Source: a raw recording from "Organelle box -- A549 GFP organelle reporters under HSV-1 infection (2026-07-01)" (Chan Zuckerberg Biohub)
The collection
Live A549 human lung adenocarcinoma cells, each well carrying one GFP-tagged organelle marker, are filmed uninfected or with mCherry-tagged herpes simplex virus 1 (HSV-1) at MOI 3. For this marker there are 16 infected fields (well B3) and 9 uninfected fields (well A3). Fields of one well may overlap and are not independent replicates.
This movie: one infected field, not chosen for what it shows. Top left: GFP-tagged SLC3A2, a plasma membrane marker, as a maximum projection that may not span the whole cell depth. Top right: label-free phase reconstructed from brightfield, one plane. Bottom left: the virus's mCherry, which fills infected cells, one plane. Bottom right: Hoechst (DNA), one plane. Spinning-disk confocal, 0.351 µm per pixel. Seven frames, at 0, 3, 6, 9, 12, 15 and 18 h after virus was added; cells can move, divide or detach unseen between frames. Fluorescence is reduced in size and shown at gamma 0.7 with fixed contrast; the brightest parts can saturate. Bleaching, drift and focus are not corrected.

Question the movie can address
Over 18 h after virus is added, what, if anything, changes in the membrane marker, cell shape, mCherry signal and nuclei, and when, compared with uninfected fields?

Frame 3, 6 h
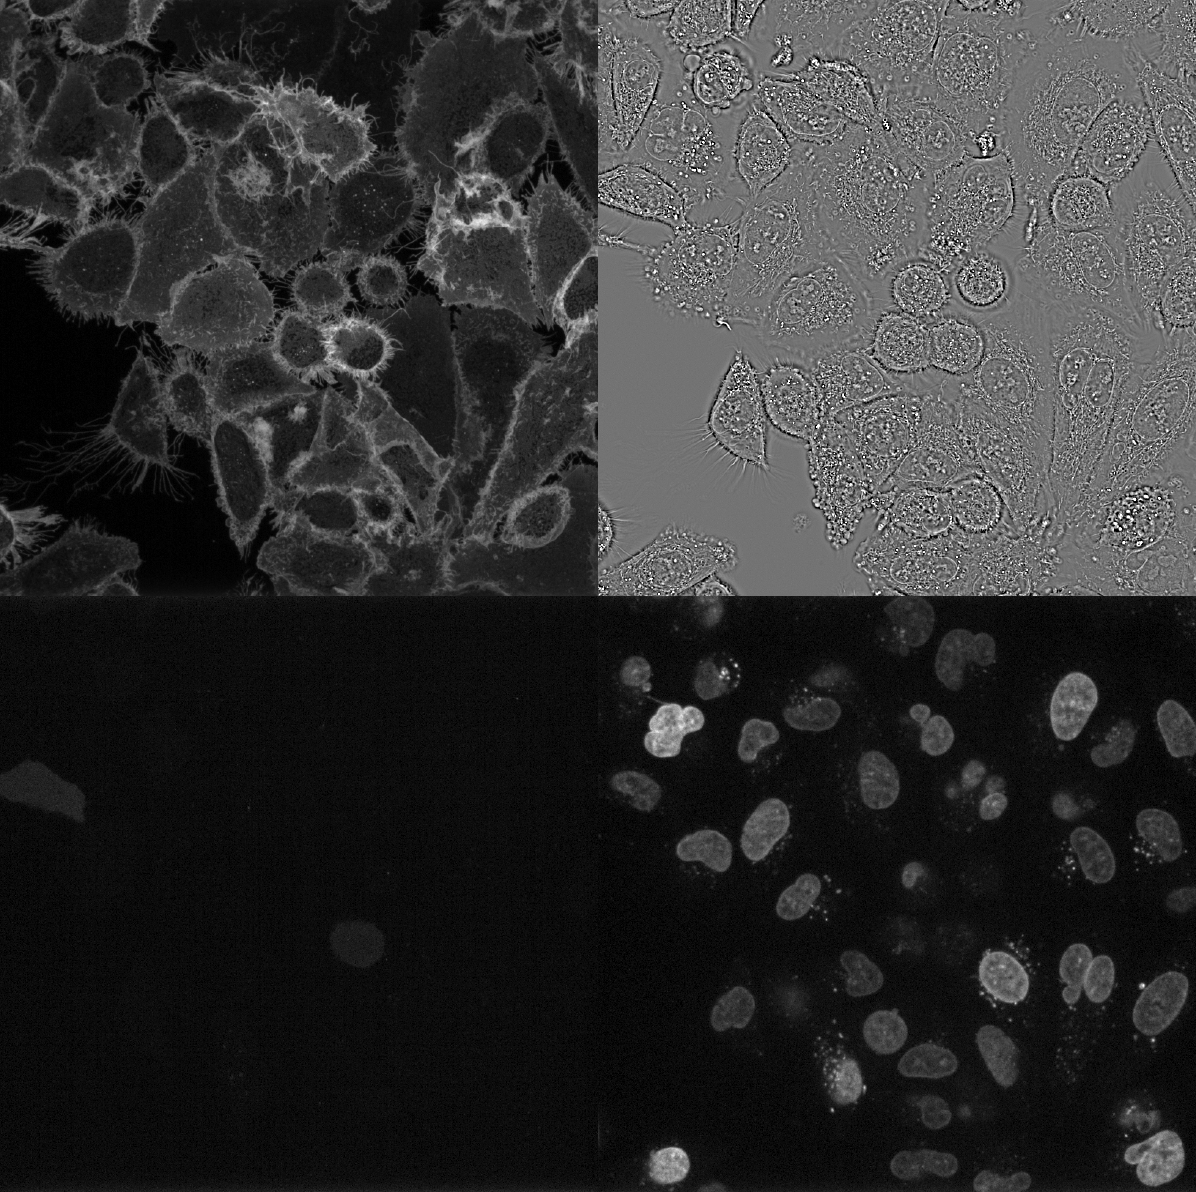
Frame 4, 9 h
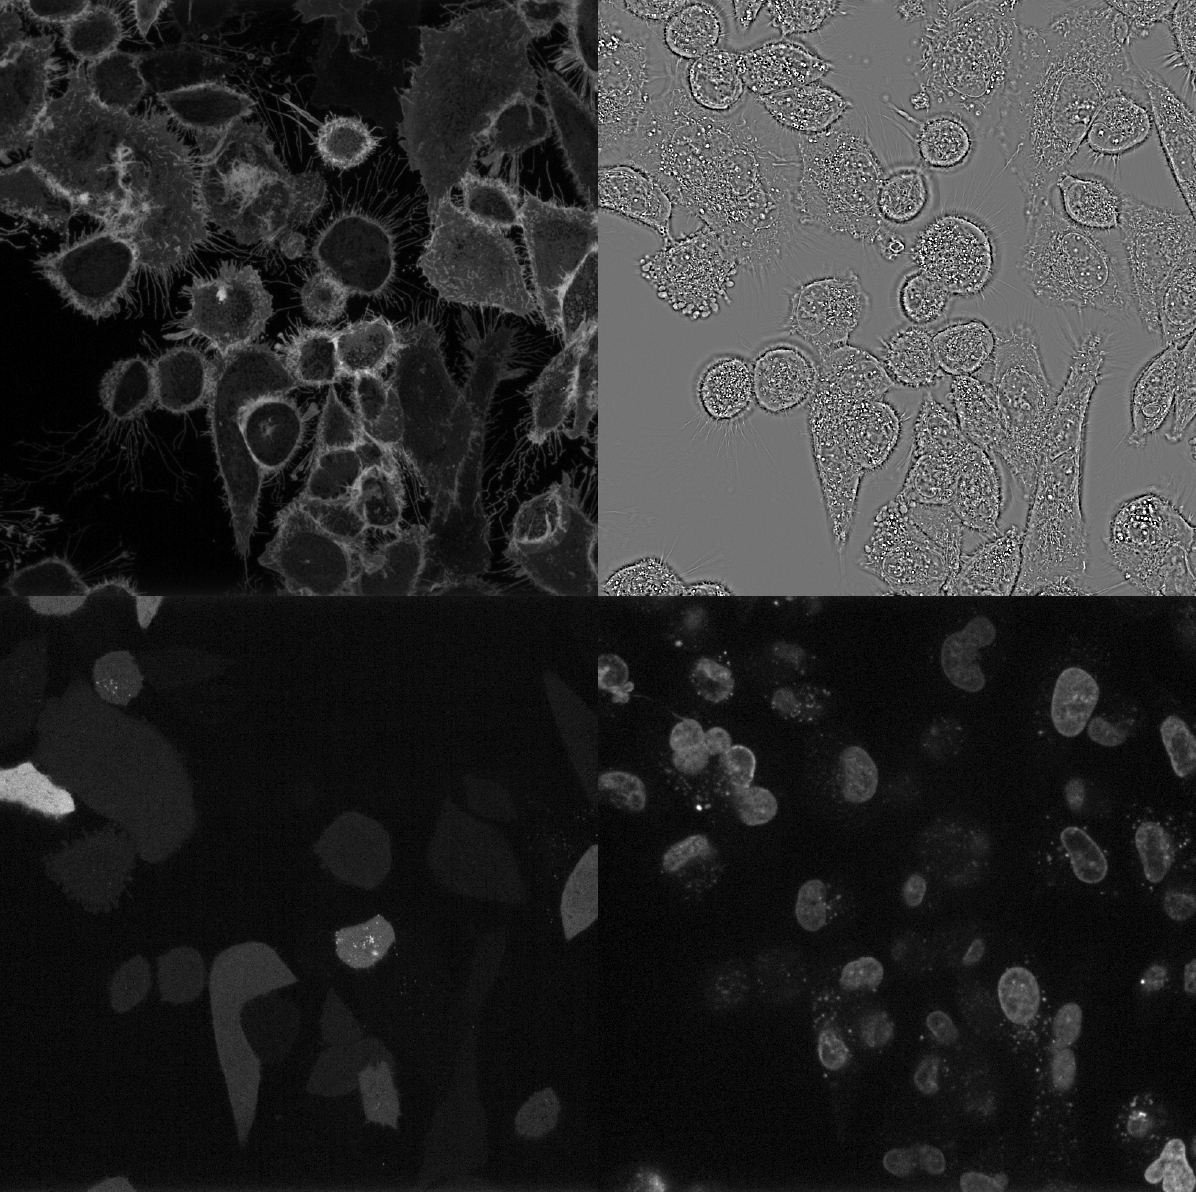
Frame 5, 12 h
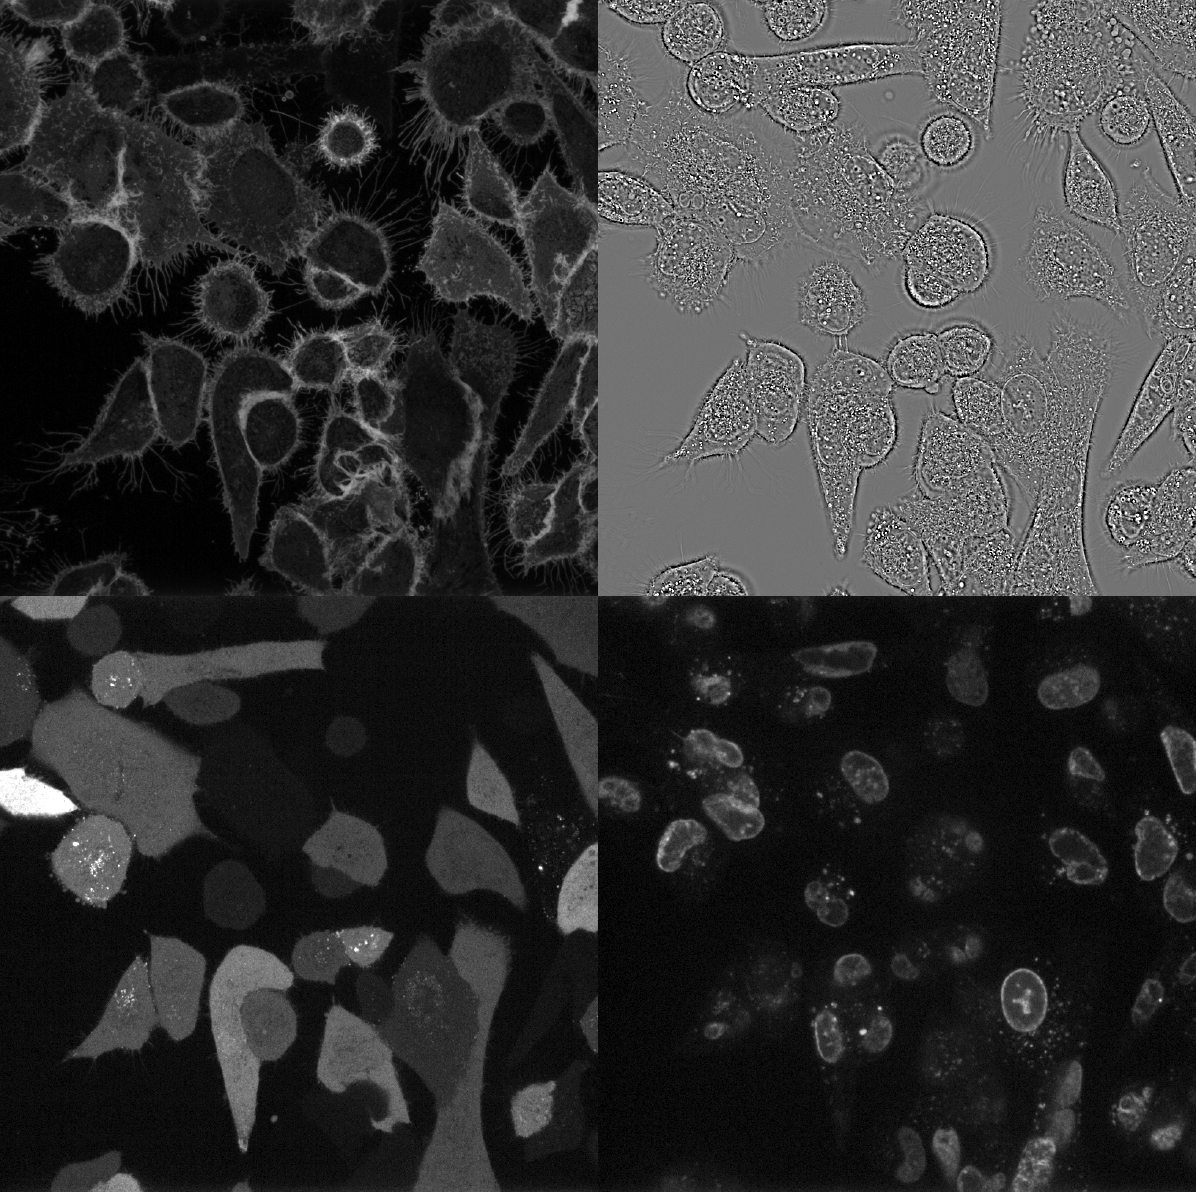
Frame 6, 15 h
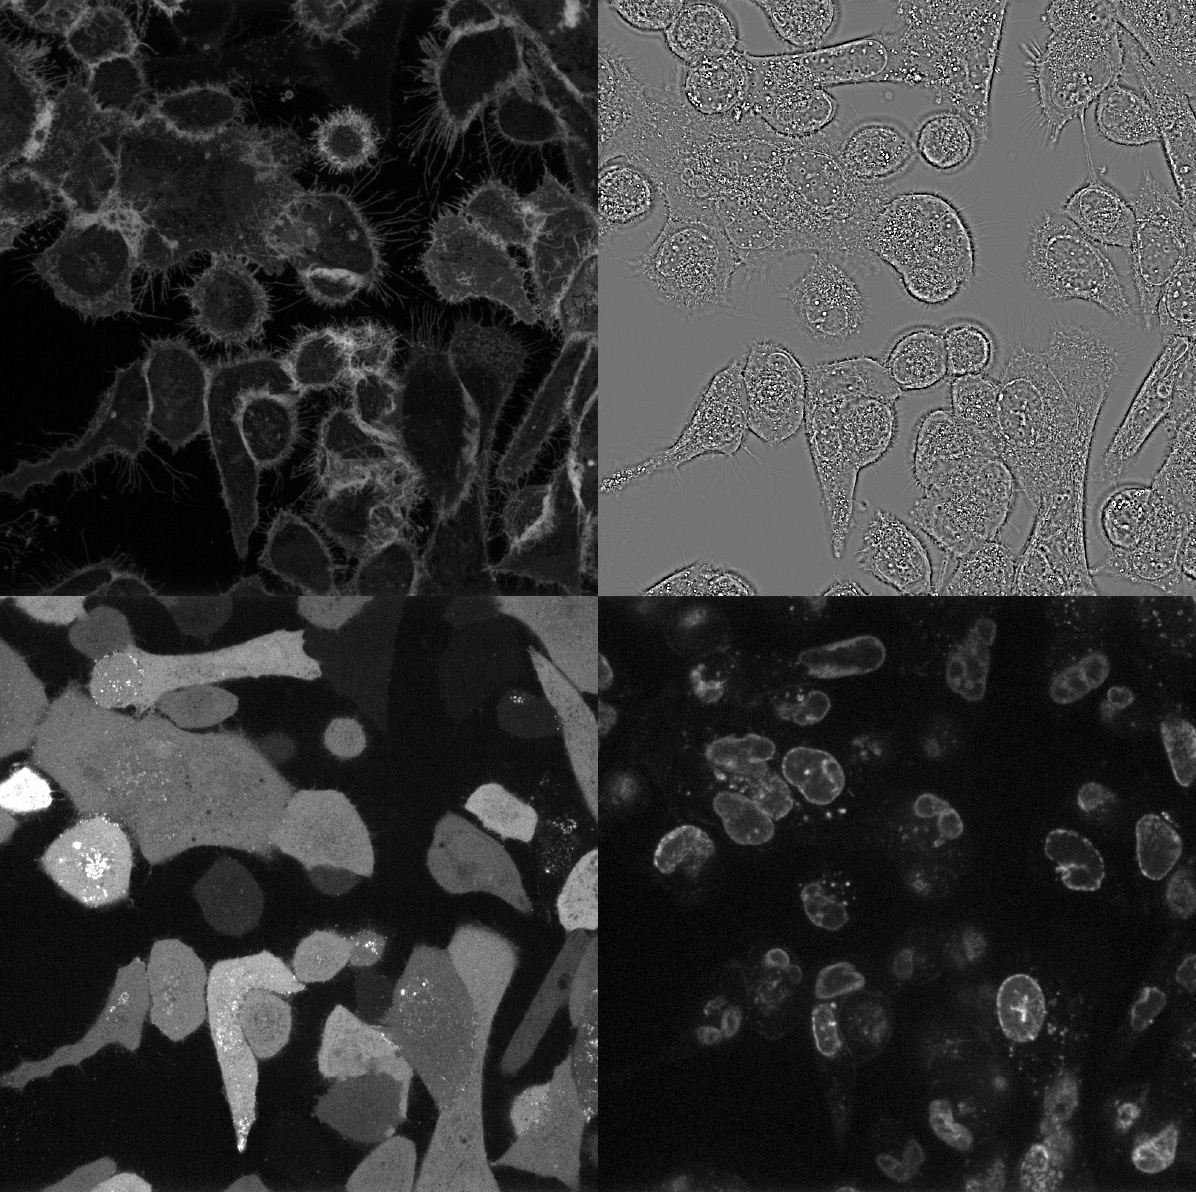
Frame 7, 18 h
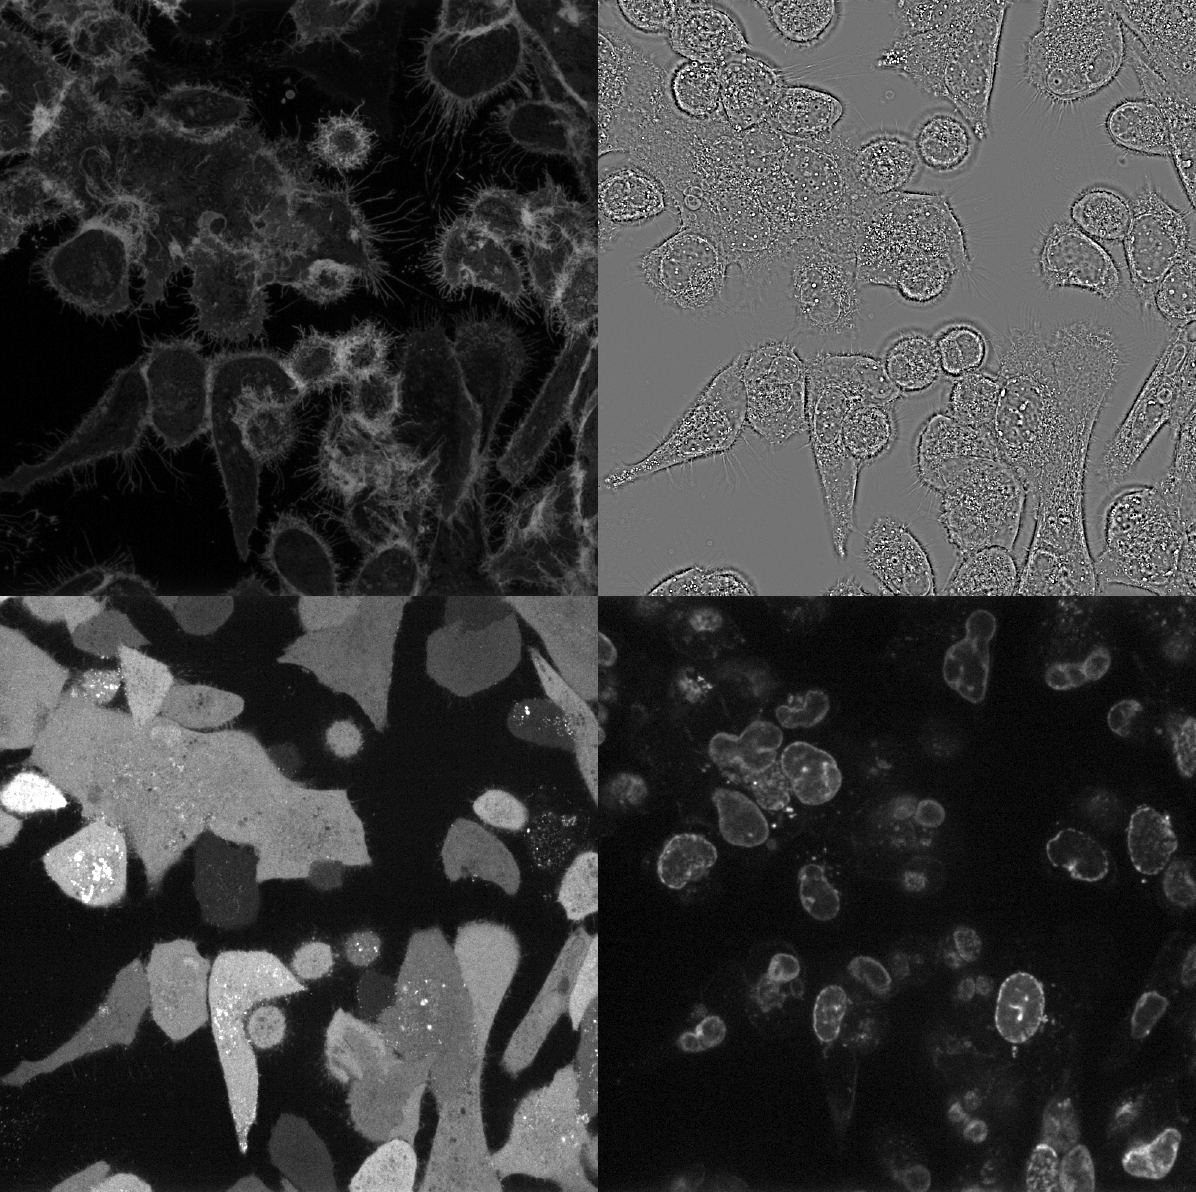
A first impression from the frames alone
Stepwise, probable HSV-1-driven fusion: a multinucleate cell absorbs two neighbours in turn. Frames: the sharp mCherry border to an almost dark spread neighbour at 12 h is gone at 15 h. The mCherry and SLC3A2 border to the bean-shaped cell at 15 h is gone at 18 h. Each time mCherry becomes continuous across both bodies. Knowledge: HSV-1 gB, gD and gH/gL can fuse cells, but most strains form few syncytia without syncytial mutations. Inference: cytoplasmic mixing fits an abrupt, even match better than independent expression. Most other touching cells stay separate, so fusion is local rather than a property of the whole culture. Fusion was not captured in progress, and single-plane mCherry could miss a thin overlap.

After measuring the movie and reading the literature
One herpes-infected cell fuses with its neighbours
In one herpes-infected patch of lung cancer cells, a cell with several nuclei merged with a nearly dark neighbour between 12 and 15 hours, so that the virus's red label evened out across both, and probably with a second by 18 hours, while most touching cells stayed separate.

What cannot be tested comes first. Proof of fusion needs photobleaching or z-stacks, and proof of viral cause needs a fusion block and an uninfected control with a cytosolic dye. These files contain none of them. One broad test also came out against: over four infected fields, touching cells that differ at least 3-fold in mCherry even out in 2 of 30 pairs at 12-15 h, no more often than pairs that do not touch (21 of 285). Level match alone is therefore not evidence of fusion, and no culture-wide claim is made.

The case itself is still strong, for 1 of 1 body followed. At 12 h the multinucleate cell holds ten times the mCherry of its spread neighbour (about 200 against 19), with a sharp step and a bright SLC3A2 ridge. At 15 h both are gone and the level is 244-301 throughout. The donor side brightened little, as dilution predicts, and the neighbour's nucleus moved 18-20 µm to join the others. Chance equality would not remove a border and move the nucleus as well.

The second merger, at 15-18 h, is probable only: the levels were already close, and the case rests on the loss of a small step and of the membrane line. A dimmer cell on the same bean-shaped body stays sharply separate. The multinucleate cell probably formed at 6-9 h, when three bordered cells became one body with even mCherry (33-37) and gathered nuclei.

Similar candidates appear in 2 of 3 other infected fields of the same well: one clear pair in B_3_7 and a gradual one in B_3_5. A second B_3_7 group shows a cleft at 18 h after seeming joined, and B_3_14 has no clear case. Two uninfected fields show no obvious syncytium by eye, a weak control.

Could the imaging make this? Gamma was undone and saturation is at most 0.44% of mCherry pixels. The SLC3A2 projection may miss part of the depth and blurs vertical position, and mCherry is one plane, so a thin overlap could hide; this is the chief doubt for event 2. Nothing between the 3 h frames was seen.

HSV-1 fusion is known. PMC10675736 reports strains with strong or small fusion in Vero cells, and PMC5962101 calls fusion rare without certain mutations or drugs. What is left as new is only a live stepwise record in A549 cells. The idea that fusion speeds the joined nucleus is not favoured: measured like its peers, it grew 1.48-fold against a 95th percentile of 1.6.

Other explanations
1) Independent late expression with the border out of focus: ~6% event 1, ~22% event 2. For: among >=8-fold pairs that do not touch, 6 of 107 reach similar levels in 3 h by themselves. Against in event 1: membrane ridge and step both vanish and the nucleus moves ~18-20 µm into the cluster.
2) One cell spreading over or under the other: ~5% event 1, ~12% event 2. For: a B_3_7 group that looked joined shows a cleft at 18 h. Against in event 1: the level is even over the whole former cell and no double border shows.
3) Incomplete division or an open bridge: ~1%. Against: separate bordered cells before, no mitosis seen at the site.
4) Fusion not caused by the virus: not excluded; the uninfected fields lack a cytosolic dye.

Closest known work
Nearest opened: PMC10675736 (passages): two HSV-1 strains; HB94 gives obvious multinucleate cells with gathered nuclei, HN19 only a small portion of membrane fusion. Same: virus-associated fusion, partial in one strain. Differs: syncytia assayed in fixed Vero cells at MOI 0.01, 24 h.
PMC5962101 (passages): cell fusion rarely occurs in HSV-1 infections; mutations in four viral genes, or salubrinal, give syncytia; a gB syncytial mutant prefers uninfected neighbours. Same: HSV-1 fusion. Differs: mainly Vero cells, nuclei counting.
PMC13556964 (passages): review of syncytium-forming HSV-1.
PMC3131258 (passages): fusogenic HF strain and derivatives making large syncytia.
PMC10892784 (abstract only): hyperfusogenic ANG gB.
PMC7948757 and PMC6570482 (searched for syncytia terms): live HSV-1 reporter imaging; no syncytium passage found.
Left as new: only the live, stepwise record of dye evening-out in A549 cells at 3 h intervals, a descriptive detail.

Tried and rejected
Counting merged borders automatically: several 'merges' in the main movie at 12-15 h were segmentation faults, so no fusion rate is given. Equal mCherry as proof by itself: rejected after the non-touching comparison. 'Nucleus doubles in area' as a special effect: rejected by the same-method measurement. The displacement comparison was capped at ~10.5 µm by matching, so the ~20 µm move has no fair null. The comparison in a check dropped some regions, including the clear B_3_7 pair, which was measured by hand. A check failed and was redone as a check.

